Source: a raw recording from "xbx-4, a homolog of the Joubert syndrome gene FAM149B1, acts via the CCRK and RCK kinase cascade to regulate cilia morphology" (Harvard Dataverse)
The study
The authors film GFP-tagged XBX-4, the worm homolog of the Joubert syndrome protein FAM149B1, in sensory cilia of live wild-type and dyf-18 mutant worms. DYF-18 is the worm CCRK kinase. The collection was made for kymographs and particle velocities in amphid, phasmid and AWA cilia; it also includes recordings the authors filed as not moving or discarded.

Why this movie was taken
It is one of several dyf-18 mutant recordings of the phasmid cilia, in the tail. Grey is XBX-4::GFP, expressed from the xbx-4 promoter (promoter and tag order inferred from the file name); dendrites and tissue autofluorescence may also appear. Single plane, one channel (488 nm), 512 x 512 px at 0.133 µm per pixel (field about 68 µm), 423 frames 0.301 s apart, 0 to 126.9 s. No stimulus recorded; age, immobilisation and body orientation unknown. Lightly smoothed, fixed contrast with gamma 0.5 (brightest spots may clip), no bleach correction. Probably motion-aligned before deposit, so shifting black borders and whole-image jumps or rotations can be artefacts.

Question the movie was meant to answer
Where is XBX-4::GFP in phasmid cilia lacking normal DYF-18, and does any of it move along them?

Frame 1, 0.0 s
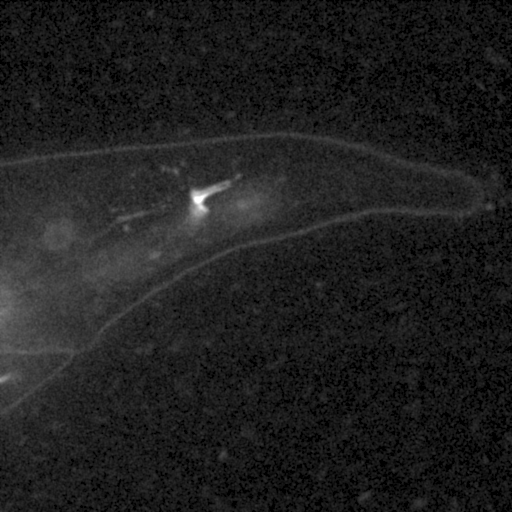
This is a *C. elegans* tail, where the PHA and PHB sensory neurons send dendrites posteriorly into the phasmid, a lateral sense organ behind the anus. Each dendrite ends in a cilium built on a microtubule axoneme. In wild-type worms, kinesin-II and OSM-3 carry intraflagellar transport (IFT) trains from base to tip, and dynein-2 brings them back. Studies in worms and other organisms link CCRK kinases to cilium length and IFT regulation, partly through MAK-family kinases such as worm DYF-5. This dyf-18 mutant therefore tests whether XBX-4 still enters cilia and travels along them without normal CCRK activity.

At the start, XBX-4::GFP is concentrated at the anterior end of the ciliary bundle, probably the ciliary bases and dendrite endings. The signal there has two lobes, perhaps the PHA and PHB bases, or one of them out of focus. From it, labelled cilia extend about 6 µm toward the tail tip, dimmer than the base, with a small spot at the far end. XBX-4 therefore reaches the shaft, though the brightest base may be clipped, so the true ratio is uncertain. Fainter streaks further anterior may be dendrites; the diffuse glow is probably partly autofluorescence. One frame cannot show whether any XBX-4 moves.

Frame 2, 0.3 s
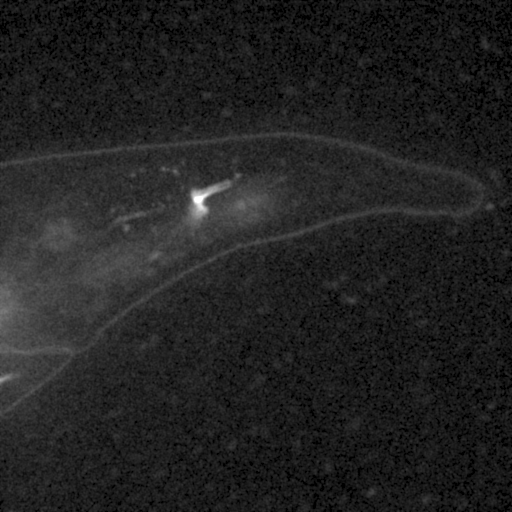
XBX-4 keeps the same distribution over this interval: the bases remain brightest, the dimmer shaft still leads toward the tail tip, and the small spot at its far end has not clearly moved. The fainter puncta and streaks anterior to the bases also hold their places, with brightness differences no larger than frame-to-frame flicker.

This does not mean XBX-4 is immobile. In wild-type worm cilia, IFT trains typically move at about 0.5 to 1.2 µm/s, so one would advance only about 0.15 to 0.4 µm here, one to three pixels, and a faint train could be lost against the continuously labelled shaft. The stable pattern fits XBX-4 held at the base and along the axoneme, but equally a steady pool through which molecules exchange. The faint specks that change outside the worm's cuticle are not ciliary transport.

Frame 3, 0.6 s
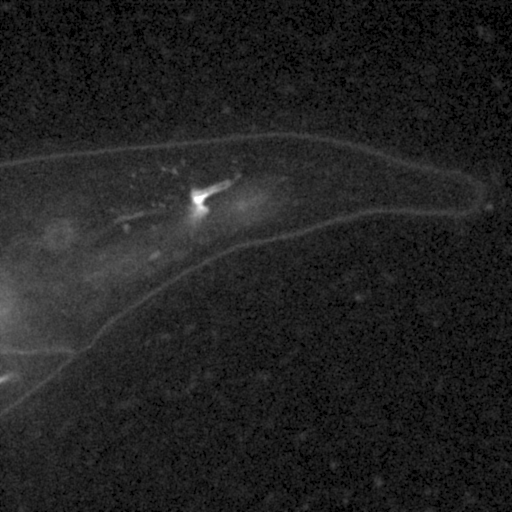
XBX-4 keeps its base-rich distribution, and this interval shows no clear transport along the cilia. The second basal lobe, the distal shaft and the main base all stay within a few per cent of where they were, so small apparent changes in the shape of the lobe or the thickness of the shaft are flicker. Nothing here points to XBX-4 leaving or entering the distal cilium. The rounded body further anterior has a brighter rim and a dimmer centre, as it did at the start. A small change in the body outline near the anus may be a slight twitch of the tail.

The puncta and short streak anterior to the bases stay in place apart from flicker, so they give no sign of dendritic transport yet. Over the first 0.6 s, an IFT train at wild-type speed would cover only about 0.3 to 0.7 µm, a small part of the roughly 6 µm shaft. Whether XBX-4 moves without normal DYF-18 therefore remains open.

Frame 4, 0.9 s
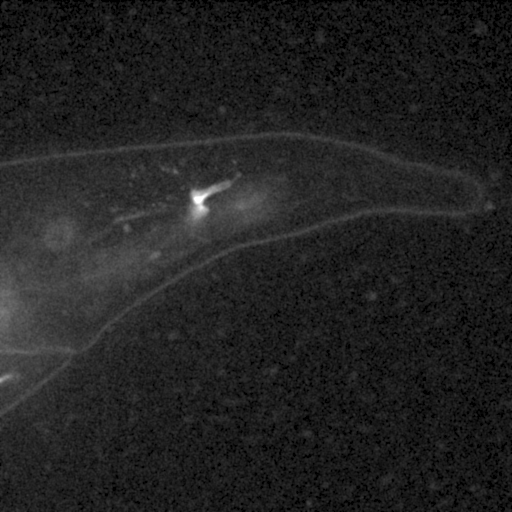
XBX-4 stays where it was, brightest at the ciliary bases and dimmer along the shaft to the tip spot, with no peak that can be followed along the cilia. The second basal lobe is as bright as it was at 0.6 s, so there is no sign of XBX-4 leaving or joining the base.

The faint streak anterior to the bases reads more clearly as a process: a thin line that starts beside the rounded body, runs toward the ciliary bases and breaks into weak beads before reaching them. That course fits a PHA or PHB dendrite carrying some XBX-4, perhaps on vesicles, though its join to a cilium is not seen. The beads do not shift detectably, so this shows where XBX-4 may lie rather than transport toward the cilium. A train at wild-type IFT speed would have covered about 0.5 to 1.1 µm since the start, but a weak one could still be hidden in the shaft's steady signal.

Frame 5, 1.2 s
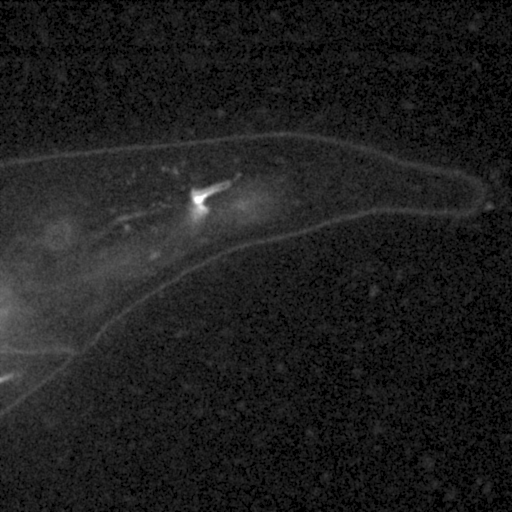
XBX-4 again shows no visible redistribution: the ciliary bases, the shaft and the spot at its far end keep their places and relative brightness. That spot now gives a little more information. A train in steady transit at wild-type IFT speed would have moved about 0.6 to 1.4 µm since the start, or roughly 5 to 10 pixels, yet the spot has not shifted noticeably. It is therefore more likely XBX-4 held or accumulating near the ciliary tip, or a piece of the distal cilium lying in focus, than a train caught in passing. A train pausing to turn around at the tip is harder to exclude.

The presumed dendrite anterior to the bases looks slightly more continuous, but its beads do not advance toward the cilium, so this is within flicker. The largest changes lie outside the worm and say nothing about its cilia. Faint traffic within the shaft remains possible.

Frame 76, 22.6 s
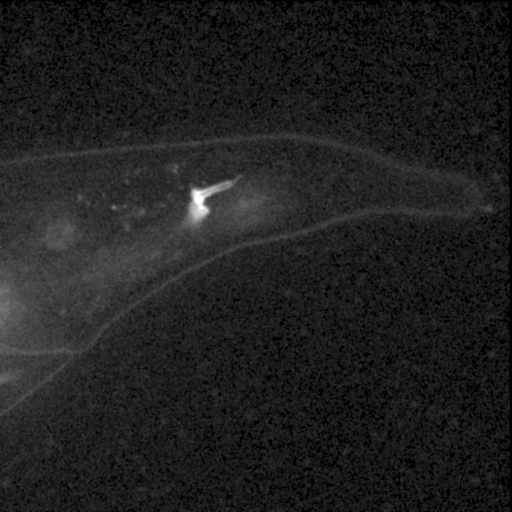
XBX-4 keeps its base-rich pattern after 21 s without normal DYF-18, so this is a sustained distribution, although molecules could still be exchanging through it. The main change came in one step between about 14.5 and 17 s: the second basal lobe became almost twice as bright and the main base at least a quarter brighter. In the same few seconds the presumed dendrite streak and the diffuse glow dimmed, other puncta appeared anterior to the bases, and the rim of the rounded body became less distinct. Structures along the whole tail changed together and in opposite directions, so a twitch or roll of the tail through the focal plane explains this far better than recruitment of XBX-4 to one base.

The shaft resolves into two closely spaced lines, probably the PHA and PHB cilia side by side. The distal spot, separate until the step, now merges into a continuous tapering shaft. This weakens my earlier suggestion of accumulation at the tip and favours a piece of cilium passing through focus. The new puncta hold their places over the last second, so they may be vesicles or autofluorescent granules. One shaft line brightens further out around 21 to 23 s, but no single peak can be followed, so transport is still unsettled.

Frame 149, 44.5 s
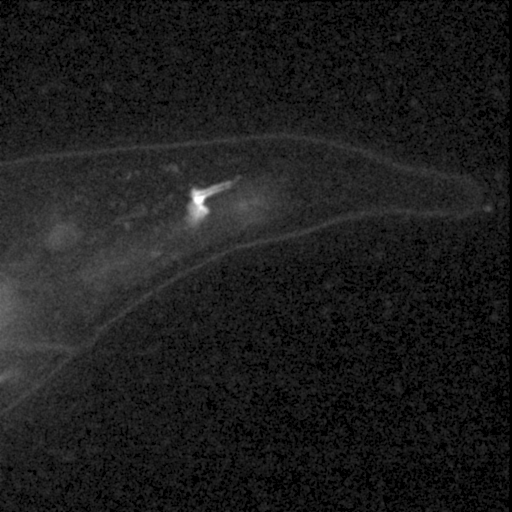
XBX-4 still follows its base-rich pattern without normal DYF-18: both basal lobes remain brightest, and the paired shaft lines, probably the PHA and PHB cilia, still taper toward the tail tip over about the same length. The second lobe has slowly faded by nearly a fifth since 22.6 s while the diffuse glow lost only about 6%, so bleaching is probably joined by a slow drift of the bases out of focus. At wild-type IFT speed, a train would cross the roughly 6 µm shaft in about 5 to 12 s, so several could have passed in this interval, yet none stands out. A train less than about 15% brighter than the shaft would easily be missed, so a bound pool and weak, balanced traffic both remain possible.

The puncta anterior to the bases are weaker than at 22.6 s, while a short, faint streak now points toward the bases. Because the outline near the anus also shifts in the final 0.3 s, slight tail movement or focus probably brought the streak into view. It may be a dendrite that was hidden earlier, rather than newly delivered XBX-4.

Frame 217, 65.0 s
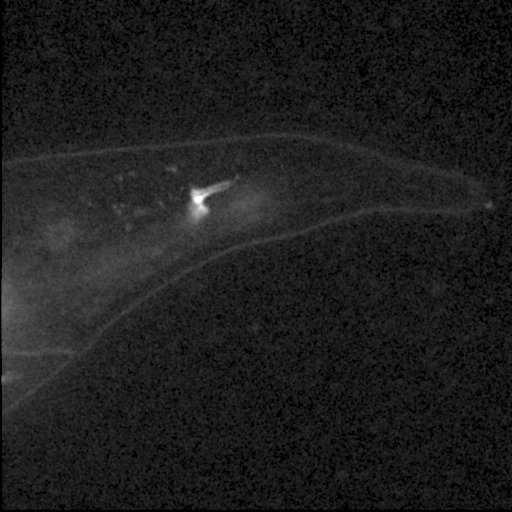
XBX-4 probably moves outward along one cilium in this interval. A faint peak, some 10 to 20% brighter than the shaft around it, advances along one of the two shaft lines from about 2 to 4.3 µm beyond the base between 51 and 56 s, at roughly 0.5 µm/s. The direction and the slow end of the IFT speed range fit a kinesin-driven train carrying XBX-4, although the peak is close to the noise and no IFT marker is present. The overall base-rich pattern stays the same, so any such traffic rides on a much larger steady pool.

The shaft and second basal lobe look slightly softer by 65 s, and the paired cilia are harder to separate. The puncta anterior to the bases are clearer again, while the short dendrite-like streak has faded. This repeats the exchange seen at 22.6 s, so the streak and puncta probably lie at different depths and alternate as the tail drifts through focus. The puncta hold their places over the last second, so vesicles carrying XBX-4 or stationary autofluorescent granules remain possible, but directed transport toward the cilia is not evident.

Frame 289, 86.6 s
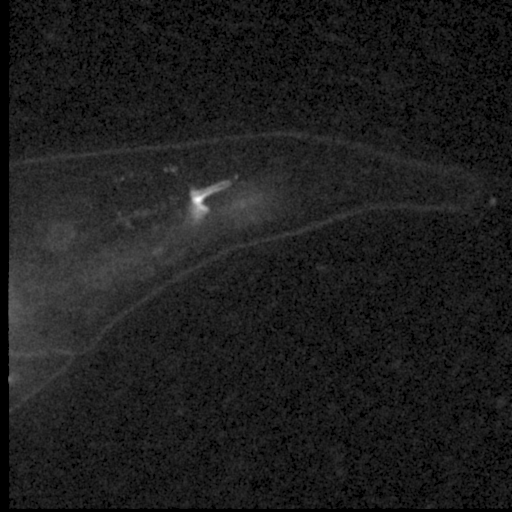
XBX-4 moves outward along a cilium here: a peak about 10 to 20% brighter than the surrounding shaft travels from about 2 to 4 µm beyond the base between 67.5 and 71.5 s, at close to 0.5 µm/s, and the distal shaft brightens over the next few seconds. A steady pool or a focus change would brighten the shaft without such a moving peak, so part of the XBX-4 is probably carried by a kinesin-driven train without normal DYF-18. No matching return movement toward the base can be followed.

The bulk of XBX-4 stays in the same base-rich pattern, and the bases dim gradually, probably through bleaching and focus drift. The distal spot again stands apart from the shaft at 86.6 s, at about its starting position. A site that recurs over nearly 90 s fits a fixed feature of the distal cilium, such as a tip pool or a segment returning to focus, better than a passing train.

Anterior to the bases, a beaded streak with a small side branch now occupies much of the area where puncta lay at 65 s, while the puncta nearer the dorsal side persist. My earlier idea that streak and puncta simply alternate at different depths was therefore too neat. The beads hold position over the last second, and their branched pattern makes a single dendrite less certain.

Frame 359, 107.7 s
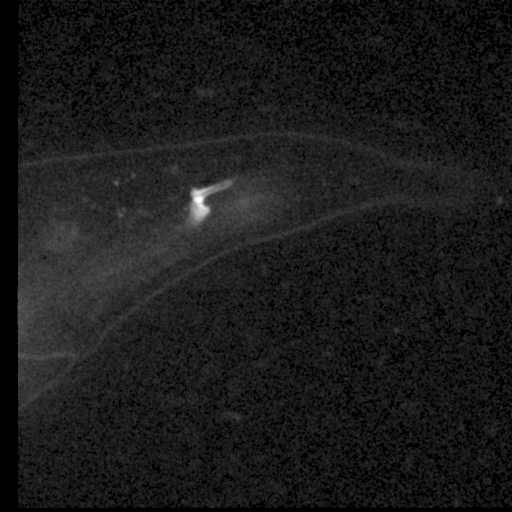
XBX-4 remains base-rich without normal DYF-18, and the main change again comes as a single step: between about 89.5 and 91 s the second basal lobe becomes almost twice as bright and the main base brightens by more than a third. Recruitment of XBX-4 could brighten a base. However, the diffuse glow dims by about a tenth in the same moment, the puncta pattern changes and the distal spot merges into the shaft, just as at about 16 s. A second twitch or roll of the tail through focus is likelier. The visible shaft then ends slightly nearer the base, which fits a distal segment or tip pool leaving focus better than ciliary shortening.

The proximal shaft again resolves into two lines, probably the PHA and PHB cilia. From about 103 s a faint peak of XBX-4 moves outward along them, from about 2 to 4.5 µm beyond the base by 107.5 s, at roughly 0.6 µm/s. This repeats the direction and approximate speed of the earlier peaks, so it is probably another train, though close to the noise. The branched streak has broken up into a few faint puncta, which hold their places over the last second and show no directed delivery toward the cilia.

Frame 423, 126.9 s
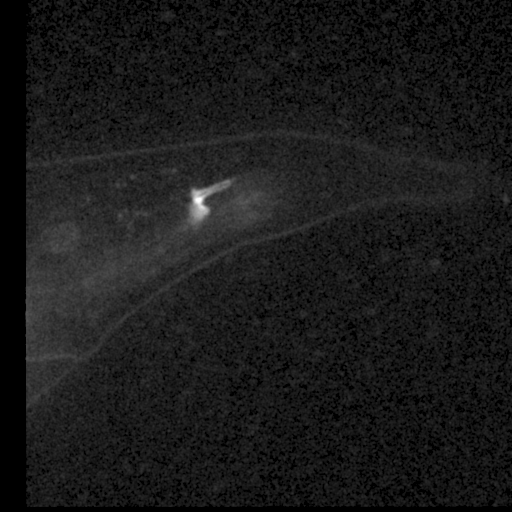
XBX-4 moves outward along the cilia in the clearest transport of the recording. From about 115 s a peak roughly 20% brighter than the shaft leaves the proximal cilium, about 2 µm beyond the base, and reaches the distal shaft, almost 5 µm out, by about 122 s. Its speed is about 0.45 to 0.6 µm/s, and it shows in both shaft lines, so the PHA and PHB cilia may each carry one. A weaker peak may follow from about 119.5 s. The direction and speed suggest kinesin-driven IFT, at the slow end of the range known for worm cilia. No return movement toward the base can be followed, but dimmer retrograde trains would be missed.

Most XBX-4 nevertheless ends the recording as it began, concentrated at the ciliary bases with a dimmer pool along the shaft, so this distribution persists for 127 s without normal DYF-18. The shaft lines still taper to about the same endpoint as at 107.7 s. Anterior to the bases, a faint branched group of beads is visible again and holds its place, and the rounded body regains a clearer rim, probably through slight focus drift.

XBX-4 therefore both reaches these mutant cilia and, in part, travels along them toward the tip.

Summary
PHA and PHB dendrites end in the phasmid, where each builds a microtubule-based cilium that motors normally supply by IFT. In this dyf-18 mutant, XBX-4::GFP is concentrated at the ciliary bases and weaker along shafts visible for about 6 µm, from 0 to 126.9 s. On this steady pool, fainter peaks of XBX-4 travel from base toward tip at about 0.45 to 0.6 µm/s: clearly at 115–122 s and 67–72 s, and probably at 51–56 s and 103–107.5 s. No return movement could be followed. Two abrupt steps, at about 14.5–17 s and 89.5–91 s, nearly double the brightness of the second basal lobe while the diffuse glow dims. Between them the bases fade slowly. Because structures along the tail change together, tail movement through focus, with bleaching, explains these changes better than XBX-4 redistribution. Puncta anterior to the bases change pattern with the steps and show no directed delivery over the short stretches examined.

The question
The movie answers both parts, the second with limits. XBX-4 is richest at the ciliary bases and extends along the shafts throughout, though clipping prevents a reliable base-to-shaft ratio. Some of it moves: normal DYF-18 is not required for XBX-4 to enter the cilium or travel toward its tip. The moving peaks are only about 10–20% brighter than the shaft, trains much weaker than that would be missed, and no IFT marker identifies the motor. Two wild-type recordings from the same collection also show brightest bases, and their clearest outward peaks move at about 0.9–1.1 µm/s. XBX-4 may therefore travel more slowly in the mutant, but with so few tracks this is only a suggestion. Loss of dyf-18 lengthens cilia of some worm neurons [PMC9391949]; the roughly 6 µm seen here in one plane cannot test that.

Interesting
First, the distal spot is separate until about 15 s, merges with the shaft at the first step, gradually separates again by 65–87 s, and merges at the second step. It could be a tip pool of XBX-4 or a cilium segment passing through focus. Because it follows the steps, I favour a fixed feature seen at changing depth, with fair confidence; z-stacks with an axoneme and IFT marker would distinguish them.

Second, the diffuse glow ventral and posterior to the bases dims by about a tenth each time the bases brighten, so it probably lies at another depth. Phasmids are paired left and right, and both appear in one field in wild-type recordings, so it might be the opposite phasmid out of focus; autofluorescence is an alternative. Confidence is low to moderate. A z-stack and a non-GFP control would test this.

Third, a round body about 4 µm across near the anus has a brighter rim in most of the recording, clearest over the first 14 s and lost near 44 s. Early on, a thin process runs from beside it toward the ciliary bases. It might be a phasmid neuron cell body with XBX-4 outside its nucleus and a dendrite leading to the cilium, but identity is uncertain. Dye filling is unreliable if these mutant cilia are defective, so a phasmid-specific cytoplasmic marker plus a nuclear marker would be better.

